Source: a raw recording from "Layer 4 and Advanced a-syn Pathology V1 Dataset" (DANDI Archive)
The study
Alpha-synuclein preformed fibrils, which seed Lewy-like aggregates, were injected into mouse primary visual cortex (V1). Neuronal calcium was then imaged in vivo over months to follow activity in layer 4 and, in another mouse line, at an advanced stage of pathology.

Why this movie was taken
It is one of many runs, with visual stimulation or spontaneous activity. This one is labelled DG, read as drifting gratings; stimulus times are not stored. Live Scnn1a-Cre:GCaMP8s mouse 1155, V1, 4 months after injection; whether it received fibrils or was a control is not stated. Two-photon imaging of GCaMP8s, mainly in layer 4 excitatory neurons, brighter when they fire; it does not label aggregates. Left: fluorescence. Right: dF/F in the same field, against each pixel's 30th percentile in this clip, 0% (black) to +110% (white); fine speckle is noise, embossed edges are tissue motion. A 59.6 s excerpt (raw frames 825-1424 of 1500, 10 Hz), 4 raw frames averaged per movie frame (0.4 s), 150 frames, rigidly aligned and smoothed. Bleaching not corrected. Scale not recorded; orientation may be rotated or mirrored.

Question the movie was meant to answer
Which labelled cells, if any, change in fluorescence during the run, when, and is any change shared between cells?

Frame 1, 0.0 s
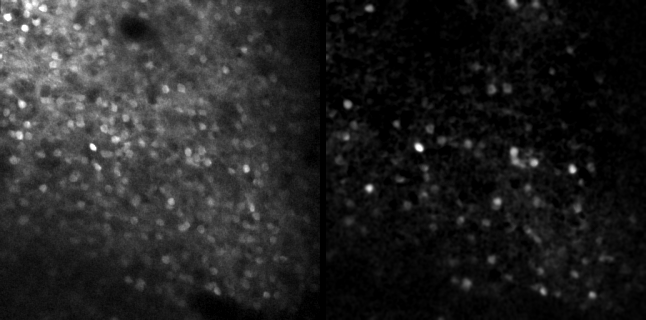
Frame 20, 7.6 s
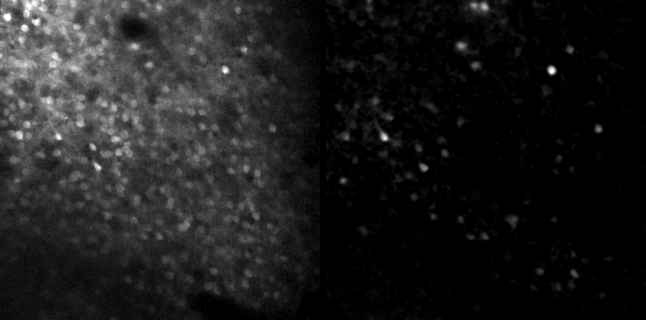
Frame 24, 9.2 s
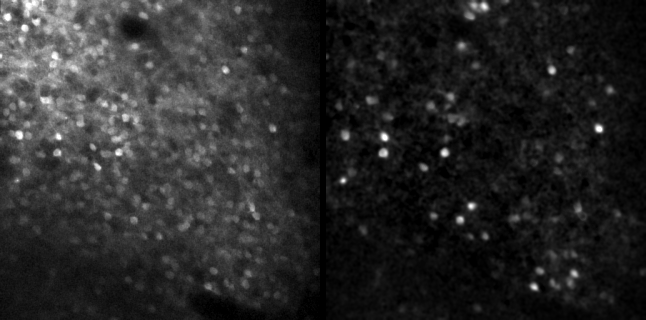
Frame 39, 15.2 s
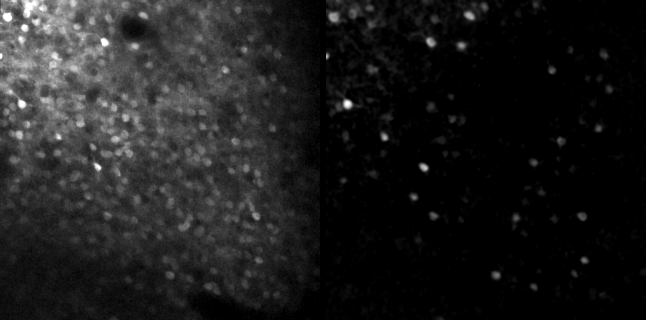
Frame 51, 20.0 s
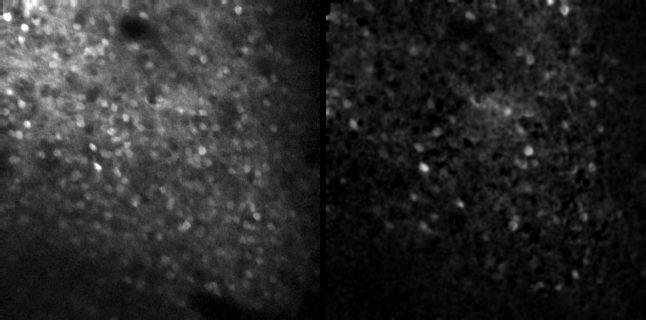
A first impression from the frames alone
Field-wide background rises and falls about every 4 s, while single-soma onsets ignore the cycle. Seen: dF/F background alternates between broad lifts and near-blank lows spaced roughly 4 s apart (for example lows near 43.6, 47.6 and 51.6 s), often nearly uniform and including the vessel. The notes report the rhythm in four grating runs from three mice but not in two spontaneous runs, with similar phase from recording start. Somata switch on at any phase, some during the lows. Inference: layer 4 may receive a stimulus-locked subthreshold or afferent signal that rarely decides which cells fire, or the cycle may be largely haemodynamic or optical. Either reading would change how dF/F should be interpreted in this dataset.

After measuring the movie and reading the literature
Background glow follows a four-second visual cycle
In three mice probably watching moving stripes, the diffuse glow of visual cortex carries a shared 4-second rhythm, and the minority of neurons with a clear switch-on did so more often while the glow was rising (266 of 383 switch-ons) rather than ignoring it.

Two tests needed to settle the cause cannot be run: stimulus times are not stored, and there is no calcium-insensitive label. What follows is therefore a measured rhythm with an inferred cause.

Layer 4 of visual cortex was filmed during runs labelled as drifting gratings. The first reader saw background lifts about every 4 s and somata ignoring them. The rhythm holds across runs; the independence of somata does not.

In four grating runs from three mice, 47 of 58 four-second cycles have their minimum in the same 2 s window; in two spontaneous runs 13 of 29 do, about the half expected. The best common period is 4.0-4.04 s, and the pooled result survives omission of any run (p<=0.0005). A 3.8% cycle added to spontaneous traces is found in 22 of 24 trials, a 2.5% one in 15 of 24. Run 8749 is not significant alone. In the main movie the rhythm explains 17% of variance, minima are irregular, the low at 47.6 s is barely a dip, and one surge exceeds every cycle.

Processing is an unlikely source. I used the left panel, so percentile scaling and black clipping do not enter. Excerpts start at 82.5, 37.9, 60 and 36 s, so an artefact tied to clip start would not give one phase from recording start. Averaging four frames strongly damps faster body rhythms, and aliasing to the same period and phase in three mice is implausible (inference).

The change grows with brightness and lateral motion does not track it. Yet dim pixels and the vessel carry larger fractional cycles in the main movie, three runs have a positive offset, and image similarity falls with brightness in two. Blood-vessel effects, known to lower GFP fluorescence during gratings, or axial motion may contribute.

For somata, 120 of 162 main-movie onsets fall on rises of neuropil in the opposite half-field (94 of 131 without the surge), and 266 of 383 over grating runs. Spontaneous runs give 108 of 156, so this coupling is general, not stimulus evidence. It covers only the 291 of 1,047 cells with a detected onset, and 8946 shows no deficit in low, falling phases. Some onsets are false by the pseudo-cell control. Onset locking to the 4 s clock is weak (pooled p 0.013-0.06), and spontaneous 8954 reaches p=0.02-0.04.

The nearest opened paper, PMC5519560, already reports grating-driven, coherent V1 neuropil more reliable than somata; layer 4 Scnn1a neuropil responses are known too (PMC6971207). No source paper was found. Nothing here bears on synuclein. This is probably ordinary visual physiology, useful as a caution about neuropil correction.

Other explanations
1. Haemodynamic occlusion as main source (about 10%). For: also multiplicative; PMC12119086 reports lower GFP fluorescence during gratings and a similar fraction of responsive cells with GFP and GCaMP; in the main movie the vessel and dim pixels have larger fractional cycles (5.2% lumen; 4.8% dimmest vs 2.7% brightest pixels). Against: GFP peaks are typically an order of magnitude below GCaMP6f there, amplitudes here are 2.6-6%, and soma onsets align with the rises. No stimulus times means the sign cannot be tested. A partial contribution is not excluded.
2. Axial motion locked to stimulus or running (about 5%). For: image similarity falls as brightness rises, r=-0.63 main and -0.54 in 8749. Against: only -0.24 and -0.22 in 8946 and 9371; neuropil brightening itself lowers similarity.
3. Monitor light leak (about 3%). For: high-minus-low fits leave positive intercepts of 7.8, 7.1, 3.2 raw units in three grating runs. Against: change grows with brightness; the dark corner of 9371 changes by about 0.1 unit against 2-7 in tissue, though some pixels there are near the display floor.
4. Processing artefact or chance (about 2%). Against: see averaging note in full report; pooled surrogates 0 of 4,000.
5. First reader's independent subthreshold or afferent cycle. Independence from somata is contradicted for detected onsets; an afferent share is untested.
6. Soma coupling from contamination. Against: it survives full subtraction and far-half neuropil.

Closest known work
NEAREST: PMC5519560 (opened, passages). Mouse V1 layer 2/3 neuropil responds to drifting gratings more reliably than neighbouring somata and is coherent over at least 200 um; vessel lumen signal is used to gauge neuropil contamination. Same: grating-driven, field-wide neuropil with sparser cells. Differs: layer 2/3, known stimulus times, not a synuclein study. Left as new: only the layer 4 GCaMP8s setting in a fibril-study cohort, no new principle.
PMC6971207 (opened, passages): Scnn1a-Cre layer 4 GCaMP6f; neuropil and soma responses to phase-reversing gratings change in opposite directions with familiarity. Same line and layer; differs in being one-photon and about plasticity.
PMC12119086 (opened, passages): GFP two-photon controls; its roughly 1% population figure is for locomotion onset, and gratings lower GFP fluorescence.
PMC8643497 (search result only, not opened): circuit dysfunction after striatal alpha-synuclein seeding.

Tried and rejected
Repeating orientation sequence: no recurrence of soma population vectors at any cycle lag. Same-time neuropil correlation between runs: no consistent sequence beyond the periodicity, overlaps mostly short. Onset phase on the 4 s clock: not significant in any single grating run once onsets of one cycle are treated as dependent. Surge-driven coupling: rejected, 94 of 131 onsets remain on rises without it. Local contamination as the source of coupling: not supported by far-half neuropil. Lateral motion: not supported. Cells' 0.25 Hz peaks after only 0.7x subtraction (51, 35, 49, 22% grating; 10, 9% spontaneous): not relied on, because contamination remains.

